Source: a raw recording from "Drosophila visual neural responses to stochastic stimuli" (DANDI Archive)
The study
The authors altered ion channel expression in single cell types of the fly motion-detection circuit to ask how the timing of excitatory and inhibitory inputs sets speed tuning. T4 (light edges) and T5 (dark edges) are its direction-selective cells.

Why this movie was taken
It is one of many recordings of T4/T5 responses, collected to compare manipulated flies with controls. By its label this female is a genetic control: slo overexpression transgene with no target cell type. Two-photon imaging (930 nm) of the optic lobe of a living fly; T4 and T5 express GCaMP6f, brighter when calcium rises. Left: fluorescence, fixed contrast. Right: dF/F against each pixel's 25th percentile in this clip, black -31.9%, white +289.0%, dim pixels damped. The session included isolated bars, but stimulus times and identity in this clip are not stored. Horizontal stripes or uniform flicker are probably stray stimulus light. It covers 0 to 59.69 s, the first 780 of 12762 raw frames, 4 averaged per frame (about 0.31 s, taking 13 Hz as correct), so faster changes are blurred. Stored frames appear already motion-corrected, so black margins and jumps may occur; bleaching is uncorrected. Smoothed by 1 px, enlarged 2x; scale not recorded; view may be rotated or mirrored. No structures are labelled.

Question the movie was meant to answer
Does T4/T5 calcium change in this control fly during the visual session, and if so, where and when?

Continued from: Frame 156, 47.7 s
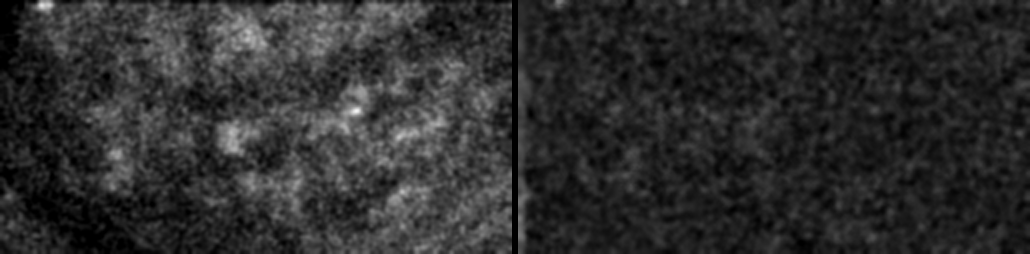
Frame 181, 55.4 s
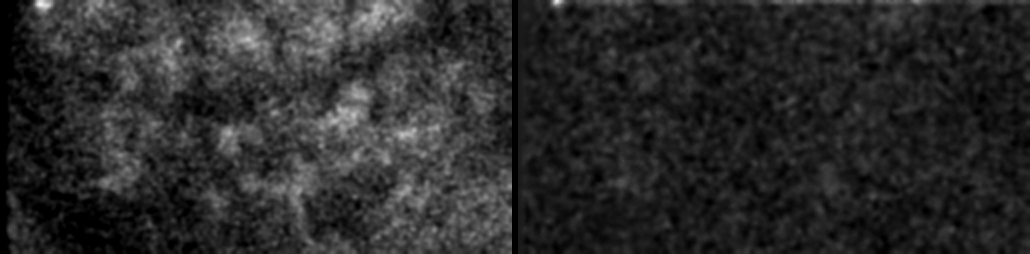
T4/T5 neurites stay near resting calcium after the outward sweep, with dF/F close to flat from 47.7 to 55.4 s. The sweep left no delayed tail, so its columns had cleared their calcium and received no strong new drive. No brief event interrupts the quiet either, apart from one small spot in the distant neuropil at 52.0 s, in the place that brightened at 27.4 s; it is too weak and short to call a response.

One elongated patch in the upper left neuropil brightens slightly at 52.9 and 54.2 s, then softens by 55.4 s. Its dF/F rise barely exceeds the noise, so weak drive is possible but not established. A thin branching process also sharpens in the lower neuropil from about 50 s without a clear dF/F response, which makes slow focus drift the likelier explanation for both. The raised strip along the top edge at 55.4 s is probably a frame-shift artefact rather than active neurites.

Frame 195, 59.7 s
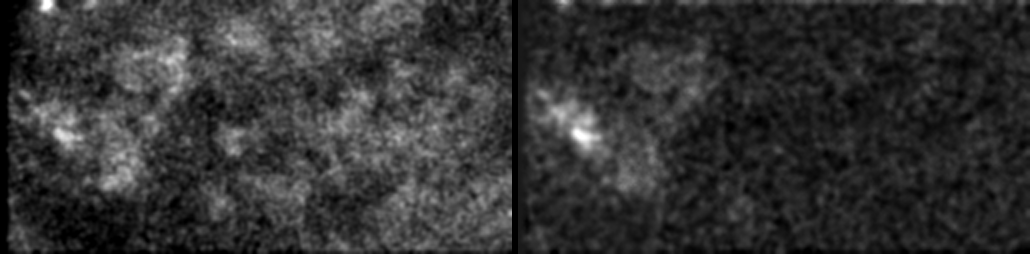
The T4/T5 neurites become active a fifth time as the clip ends, after a weak lead-in. From 56.9 s the looped region and the branched patch below it show a faint rise that holds for over 2 s. By 59.7 s a separate diagonal cluster nearer the outer margin, flat at 59.4 s, has a core at the top of the dF/F scale, probably because a few neighbouring cells were suddenly driven strongly.

Weak rises also came before the 11 and 34 s responses, but not before those at 23 and 46 s. They go with brightening of the lower margin and a change in the fine pattern of distant neuropil, so focus change is the likelier cause, though subthreshold drive is not excluded. Focus change explains the compact new cluster poorly, because distant neuropil stays flat.

The outer start resembles 10.8 to 11.1 s, but no inward advance can be followed here. The five episodes begin roughly 10 to 14 s apart. Four other control flies respond at nearly the same clip times, mostly with the same order of opposite sweep directions, two one way and then two the other. T4/T5 calcium therefore changes locally and in opposite sequences, very probably locked to a shared stimulus schedule, although the stimulus itself was not stored.

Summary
T4 and T5 neurons probably combine excitatory and inhibitory inputs from neighbouring points in visual space, so that a suitably moving edge depolarizes them and calcium enters through voltage-gated channels. GCaMP6f reports that calcium. Here most labelled neurites stayed near resting calcium, interrupted by five local episodes in the left half to middle of the imaged neuropil. At 10.8 to 11.1 s neurites beside the outer margin responded, and activity moved inward by 12.3 s, with a tail to about 14 s. A second, briefer inward sequence ran from 23.1 to about 25 s. At 33.8 s an inner patch led a sweep outward, which reached the left cluster at 34.5 s and the outer margin at 34.8 s; the cluster then cleared over about 3 s. From 45.8 to 47.4 s activity again swept outward, from the same inner patch. A fifth response was under way at the outer margin at 59.7 s, when the clip ended. These sequences fit edges driving neighbouring columns in turn, with pumps and exchangers clearing calcium afterwards, but the stimulus was not recorded and focus drift may distort some weak signals.

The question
Yes: T4/T5 calcium changes in this control fly, in restricted groups of neurites near 11–14, 23–25, 33.5–37.5 and 45.8–47.4 s, and again at 59.7 s. The 12.0 s frame shows the left cluster and deeper group active together, and 33.8 and 34.5 s show the inner patch and then the cluster. Frames at 0 and 45.2 s show the resting state, while 28.3 s shows only weak, ambiguous rises. Distant neuropil stays flat during the strong responses, so movement is an unlikely main cause. Four other control flies respond at nearly the same clip times, so vision is very probably the cause and spontaneous activity unlikely. Which stimulus drove each response is unknown, and T4 cannot be separated from T5.

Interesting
Activity crosses overlapping neuropil in opposite orders, inward at 11–12 and 23–24 s but outward at 34 and 46 s. The inner patch responds only in the outward sweeps and the deep spots mainly in the inward ones, while the left cluster joins both. Neighbouring columns, perhaps of different subtypes, may be following opposite edges. I am confident of the reversal, which the other controls largely share, but not of the subtypes. Logged stimuli and subtype-specific GCaMP would test this.

The left cluster clears slowly after 11 and 34 s, with a time constant near 1 s, while the inner patches and the 46 s sweep clear in about half that or less. Longer synaptic drive or a larger calcium load could explain this; peaks clipped by the display limit confidence to moderate. Simultaneous voltage and calcium imaging, at varied edge speeds with a reference dye, could separate these causes.

Weak rises precede the strong responses at 11, 34 and 59 s, but not those at 23 and 46 s. They go with brightening of the lower margin and changing texture elsewhere, so focus change is the likelier cause and subthreshold drive only a possibility. Repeated trials aligned to stimulus onset, with volumetric imaging to correct focus, would show whether the rises recur.

